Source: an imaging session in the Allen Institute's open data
# A slow pulse in motor cortex, and a neuron that did not learn

This mouse was meant to learn to switch on one neuron in its motor cortex. In 25 minutes of trying, that neuron showed no clear change. The tissue around it, however, was doing something nobody had asked for. A little less than every two seconds, the signal at every recorded cell swelled and faded together.

The pulse was already running while the mouse rested, and most neurons' large bursts then bore little relation to it. Once the task began, the bursts gathered on its upswing, and so did the start of the animal's bouts of licking. The neuron that controlled the reward followed the same beat and showed no response to the tone that opened each trial. The session is a portrait of upper-layer motor cortex following a beat that the trials did not set, while a training procedure fails to take hold.

## The circuit and the task

Layer 2/3 of motor cortex is a sheet of interconnected, mostly excitatory neurons. They receive input from sensory cortex, frontal cortex and thalamus, and they excite the deeper cells that command movement. Their cell bodies sit in a dense felt of axons and dendrites called neuropil.

The animal was a head-fixed, 20-week-old male whose excitatory neurons made GCaMP6s, a protein that brightens when firing lets calcium in. A two-photon microscope followed 22 hand-picked cells, 125 micrometres deep in primary motor cortex, about 19 times a second. Each cell's signal includes some light from the surrounding neuropil. Here a "burst" means a rise of at least 100% of baseline brightness within about 0.4 s, over and above the signal that all cells share. It probably reflects several spikes. Single spikes go uncounted.

One cell, the conditioned neuron, was linked to a motorised water spout. I call the other 21 its neighbours. After a tone, the spout stepped towards the mouse whenever that neuron's brightness exceeded a threshold, faster for brighter signals. Nine steps within ten seconds earned a drop of water at the next lick, and the next trial then waited until the neuron fell quiet. In published work with this task, mice typically raise the chosen neuron's activity within tens of trials, while most other cells change little (Daie and colleagues, 2026, preprint).

This session comprised four minutes of rest, nine trials with a more responsive spout, and a main block of 127 completed trials. The mouse won all nine early trials but only 51 of the 127. Its previous training is not recorded. Imaging started about a third of a second after the behaviour clock, and all timings allow for this.

## 1. The whole field pulses at about 0.6 Hz

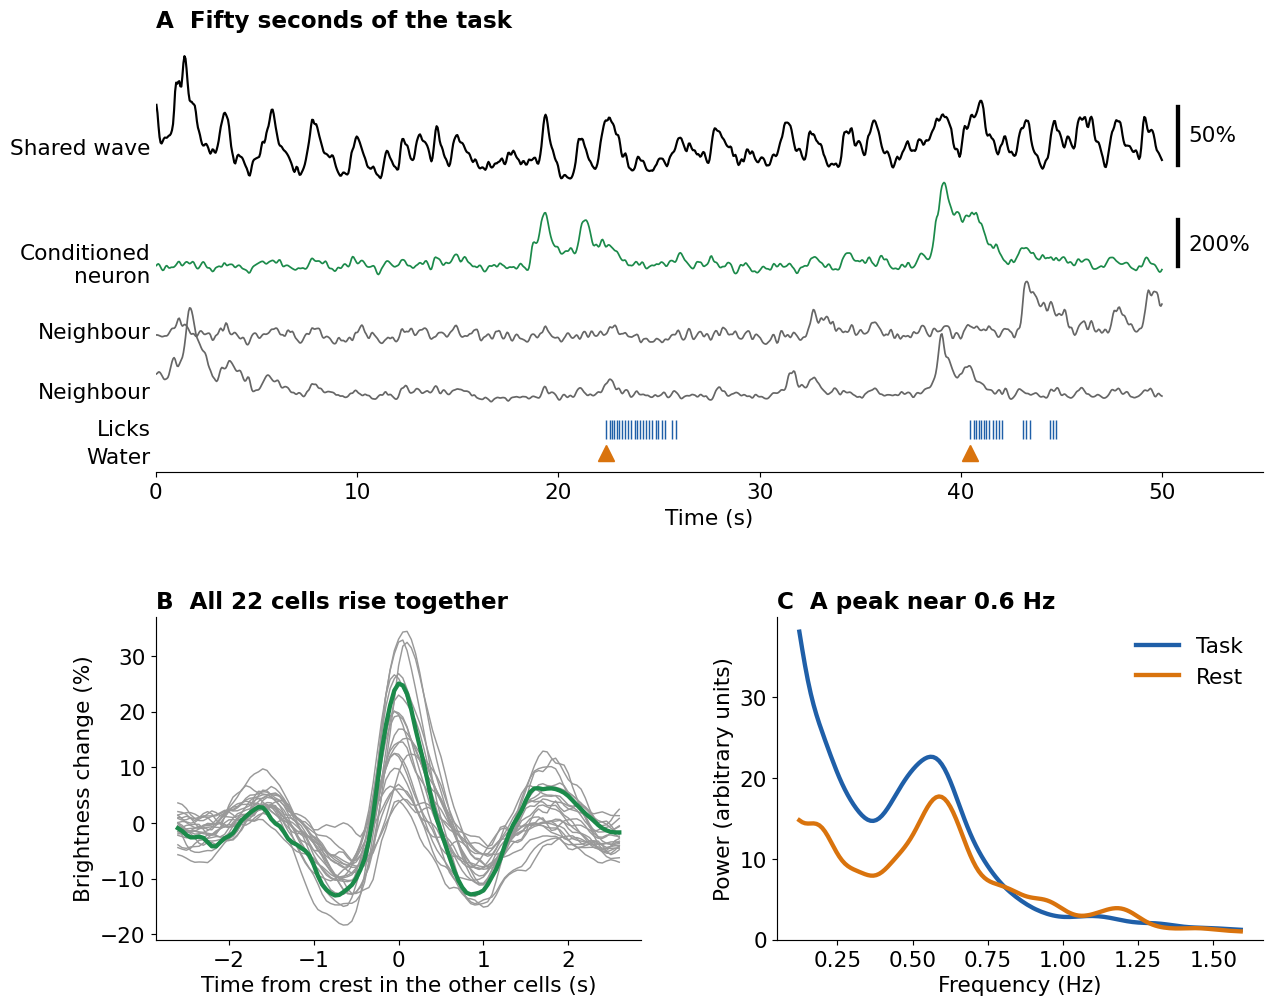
The shared wave, the median signal across cells, crested about 28 times a minute during the task (panel A). A typical crest stood 27% of baseline brightness above the adjoining troughs and was 0.75 s wide. The rhythm was loose: the median gap between crests was 1.9 s, and the middle half of gaps ran from 1.5 to 2.5 s. Its spectral peak, a hump on top of slower fluctuations, lay at 0.55 Hz in the task and 0.59 Hz at rest (panel C).

All 22 cells carried it, in step to within about a tenth of a second (panel B, conditioned neuron in green). Two separate halves of the population gave much the same wave, with a correlation of 0.76 at these frequencies. The tone did not reset it, and it persisted through every quarter of the session.

Movement of the brain under the microscope explains little of it. Measured displacement, though coarsely sampled, accounted for only about 8% of the wave's variance. A fluctuating laser or passing blood would scale each cell's light in proportion. Yet in the fading tails of bursts, cells that were twice as bright carried a wave only about 30 to 60% larger. Part of the wave is therefore added light. Its likeliest source is the neuropil, where it would report the summed activity of many excitatory axons and dendrites. The cells' own weak firing may supply the rest.

One concern remains. Some GCaMP6 mouse lines, including one with this animal's indicator gene, produce brief epilepsy-like discharges, most prominently in a region that includes motor cortex (Steinmetz and colleagues, 2017). They recur 6 to 30 times a minute, a range that includes these crests, and may appear mainly in the neuropil. Those events are stereotyped, whereas these crests varied widely in size. But a slow indicator would blur even a sharp discharge, and only an electrical recording could exclude that reading.

## 2. Neurons burst rarely, and each has its own tie to the wave

Beneath the shared pulse, the cells led largely separate lives. The median cell burst 3.1 times a minute, with a range of 0.7 to 7.0. A typical burst added 173% to baseline brightness, and one in ten added more than 337%. Large isolated bursts faded to half height in about 0.9 s. The median correlation between two cells was only 0.08. An average crest came with bursts in just 1.5 of the 22 cells, and 28% of crests came with none. Since the experimenter picked these cells, the full population is probably sparser still.

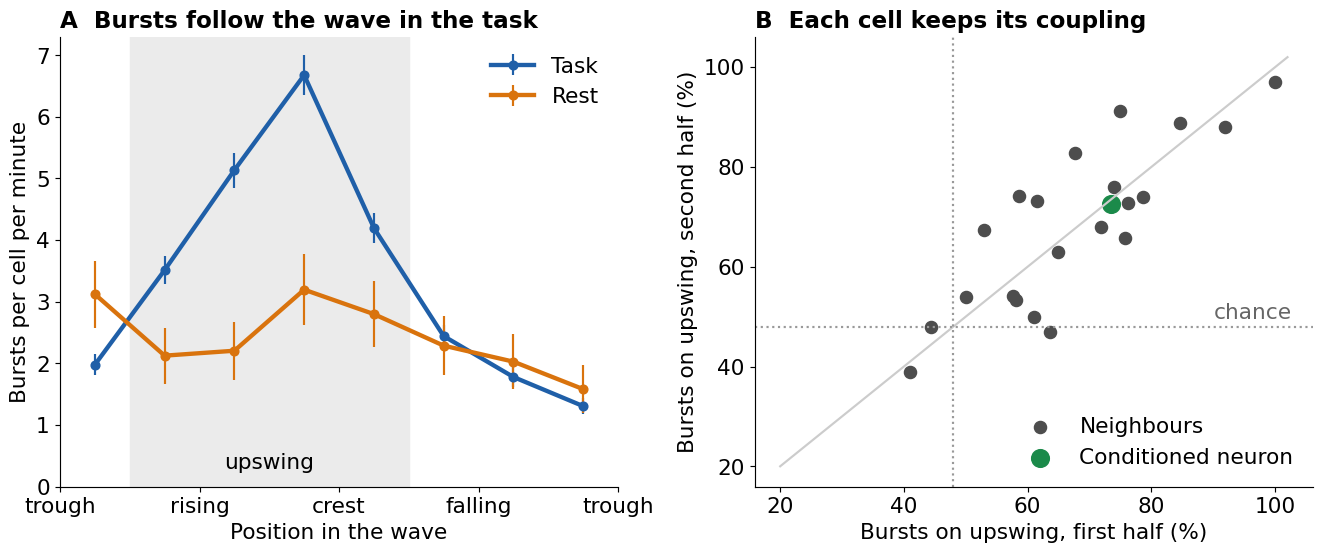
When cells did burst, they favoured the upswing, the half-cycle from early rise to just past the crest (shaded in panel A). Of 1,822 bursts in the task, 70% began there, against 48% expected by chance. The rate just before the crest was about five times the rate approaching the trough. Fifteen of the 22 cells were individually locked to the wave (p < 0.01 against time-shifted bursts).

This is unlikely to be the wave nudging small signals over the criterion for a burst. Each cell was compared with the wave in the other cells, and bursts above 300%, more than ten times the size of a typical crest, were locked just as tightly.

Cells differed greatly. One began 132 of its 134 bursts on the upswing, while several were indifferent. The conditioned neuron was unremarkable, at 73%. These differences lasted: a cell's coupling in the first half of the session predicted its coupling in the second, with a correlation of 0.83 (panel B).

A plausible mechanism is a common, rhythmic drive that reaches cells through connections of unequal strength. The drive would set when a cell is likely to fire, while other inputs and local inhibition decide whether it fires on a given cycle.

## 3. At rest the wave runs but recruits few bursts

The surprise is that the wave was nearly as large at rest, 24% against 27%, yet only 52% of 196 resting bursts began on the upswing. That is close to chance. In the first nine trials, minutes later, the figure was already 71%.

The task added bursts in one half of the cycle. On the upswing, the rate doubled from 2.4 to 4.9 per cell per minute. In the other half it barely moved, from 2.1 to 1.9. Of the three most tightly coupled cells, one produced no bursts at rest and 124 in the task. The other two kept their timing even at rest, with 17 of 19 bursts on the upswing.

A change in which cells were active does not explain the contrast. The same mix of cells, bursting with their task timing, would have given 67% (95% range 60 to 73%). Nor is the short, interrupted rest recording to blame. No four-minute stretch of the task fell below 65%, and the whole task still gave 68% with the same gaps cut into it. There was only one such rest recording, however, and arousal was not measured.

The presence of a rhythm and its grip on the cells thus appear to be separable. My guess is that expecting water raises the cells' excitability, so that a drive too weak to trigger bursts at rest becomes sufficient. Alternatively, the task may attach real movements to each cycle, and the cells may fire with those. One observation favours movement. In the task, tiny sideways shifts of the brain accompanied the wave even when no lick was registered (correlation 0.24). At rest they did not (0.00).

## 4. Bouts of licking begin on the upswing

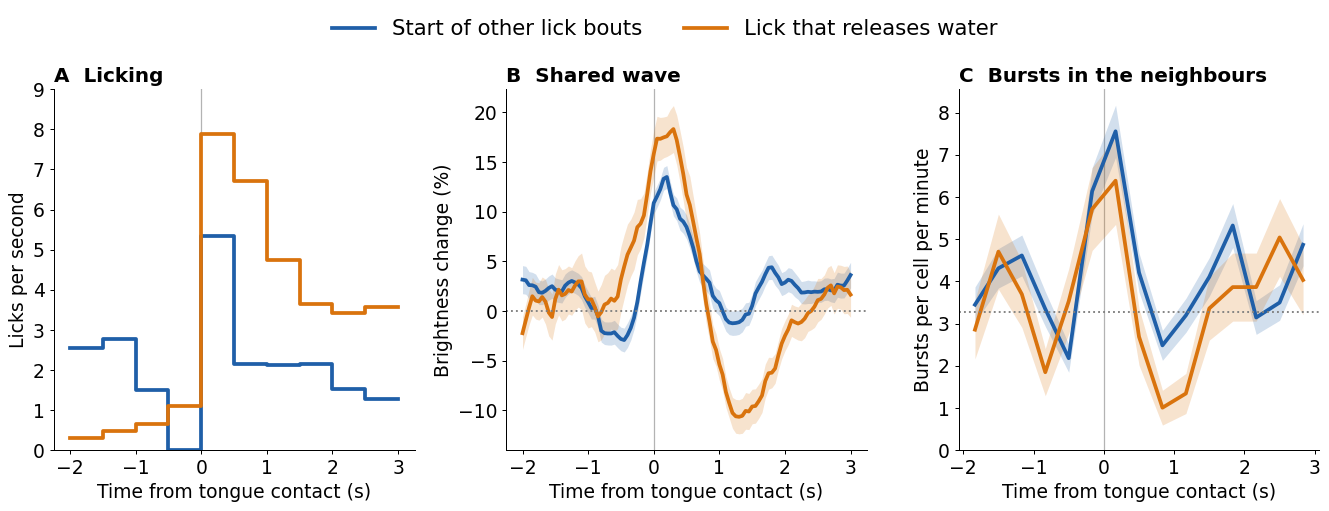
The mouse licked in bouts, at about 6.6 licks a second. Within a run of bouts, one began every 1.8 s or so, close to the spacing of the crests. Leaving aside the licks that released water, 144 of 169 bouts (85%) began on the upswing. Spout movement was not the cause, because the figure was 87% for bouts made after reward, with the spout standing still.

On average the wave turned upward about half a second before the tongue touched the spout and crested 0.2 s afterwards (panel B, blue). The neighbours' burst rate doubled around the first contact, from 3.3 to 7.0 per minute (panel C), against about 5 on upswings without licking. Most neighbours brightened at bout onset, especially those most tightly tied to the wave (correlation 0.71). That is largely expected of cells that follow the wave: only three to five brightened more than their coupling away from licking predicted.

Contact with the spout cannot be what generates the wave. For 72% of crests there was no lick within a second. More than five seconds from any lick, the wave was just as large and bursts were just as well locked, at 69%.

But the sensor reports only contact, and it rarely registered any until the spout had made six of its nine steps. Licks into the air, whisking and sniffing were invisible. Movement-related activity is known to be widespread in the mouse brain (Wang and colleagues, 2025). The wave could be a cortical rhythm that opens windows for action, or the cortical trace of a mouse that stirs its face every two seconds. Its head start on the tongue does not decide between these, since jaw and tongue must move before they touch anything.

## 5. Bursts pause briefly as drinking begins

If these cells simply tracked tongue movement, they should stay busy while the mouse drinks. Instead they paused (orange in the figure above). From 0.5 to 1.5 s after water arrived, the mouse licked 5.7 times a second, and the neighbours' burst rate halved to 1.7 per minute (p < 0.01 against shifted reward times). Eighteen of the 21 fell below their usual rate. The wave sank into a trough about 10% of baseline below its average and recovered by roughly 2.5 s.

The pause was little deeper than an ordinary trough: after crests with no licking nearby, the rate fell to about 2 per minute. Averaged over the first three seconds of drinking, it was a normal 3.5. Still, other lick bouts showed little such pause, giving 3.1 at the same delay. Water need not be the reason. Other bouts that lasted long enough to match the lick rate gave an intermediate 2.6, not reliably different from drinking (p = 0.06).

These cells thus seem more concerned with starting a bout than with sustaining it. That fits the established view that brainstem circuits generate the licking rhythm itself. Cortex may help launch the action and leave the individual licks to the brainstem.

## 6. The conditioned neuron was not brought under control

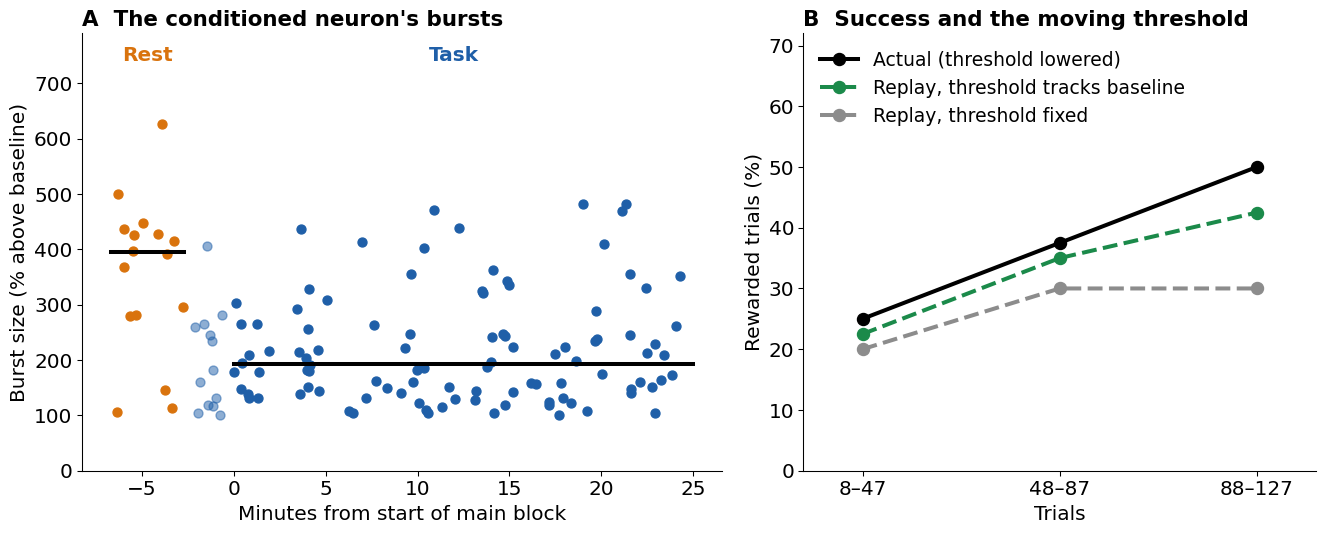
The conditioned neuron's bursts did earn the water. One preceded 44 of the 51 rewards, but occurred in only 25 of the 76 failed trials. Yet the neuron burst 4.0 times a minute at rest and 4.0 times a minute in the main block. It reached about 8 in the nine early trials (pale blue in panel A), but this did not last. Across the four quarters of the main block its rate was 4.3, 3.6, 4.3 and 4.0, and burst size showed no trend.

Its timing was no better. It burst 3.6 times a minute while bursts could move the spout and 5.0 times a minute when they could not. The rules alone produce that gap, because a run of bursts ends one trial and delays the next. A simulation of the spout, driven by the recorded signal, reproduced the outcome of 124 of the 127 trials and earned 50 rewards. With trials started at random moments, it earned 51 on average. The neuron's activity was no more useful after the tone than at any other time.

The neighbours gave little sign of preparing for trials either. None brightened reliably in the 1.5 s after the tone, and their activity before it did not predict success.

The conditioned neuron's bursts actually shrank when the task began, from a median of 394% in its 16 resting bursts to 192% (black bars, p < 0.01). The neighbours' bursts stayed near 170%. Fading of the indicator is an unlikely cause, because the drop was present in the first nine trials, when baseline brightness was unchanged. Nor does the cell seem to have been picked in a lucky spell, since the seven resting bursts that followed its selection were just as large. My guess is that stronger inhibition in the engaged cortex cuts its bursts short. Whatever the cause, the spout in the main block reached top speed only at a brightness that the working neuron almost never attained.

## 7. The feedback was noisy, and the rules moved

The experimenter made the spout about 40% less responsive for the main block, and success showed no overall trend within it: 38% in the first half and 43% in the second. The mouse won six of the first seven trials, then 25%, 38% and 50% in successive sets of 40. Those three sets alone look like learning (panel B). But the experimenter lowered the threshold by 22% over the block, while the neuron's baseline dimmed by about 15%.

With the threshold held fixed, the same activity would have improved only from 20% to 30%. With the threshold tracking the dimming baseline, the fairer comparison, it would have gone from 23% to 43% (p = 0.09). A modest real recovery is possible, then, but it is not established, and it never brought back the early success.

Only 48% of spout steps came within three seconds of the start of a burst. The rest were driven by smaller fluctuations, which may include the cell's own weaker firing, and 74% of those fell in the bright half of the shared wave. The wave mainly decided when these stray steps came: flattening it in the simulation removed just one reward. Still, about half of the movement that the mouse could sense did not report a burst in the chosen cell.

Learning this task presumably requires the brain to discover which activity pattern moves the spout and to strengthen the inputs that produce it. Here the useful event came about once in 15 seconds, amid frequent stray steps. That may have made the right neuron hard to single out. However, mice in the published work learned with a threshold at the neuron's median resting brightness, which should admit still more stray steps. One session cannot show why learning failed.

## What this session adds

In this one mouse, the rare bursts of layer 2/3 neurons and the onset of licking both kept time with a slow shared pulse, while the trial tone drew almost no response from the cells. Each neuron had a stable degree of attachment to that pulse in the task, and few showed it at rest. Whether the pulse is a normal rhythm of motor cortex, an echo of unseen movements or a peculiarity of this transgenic animal remains open. The session's face video, not available here, and an electrode beside the imaged cells would help tell these apart.

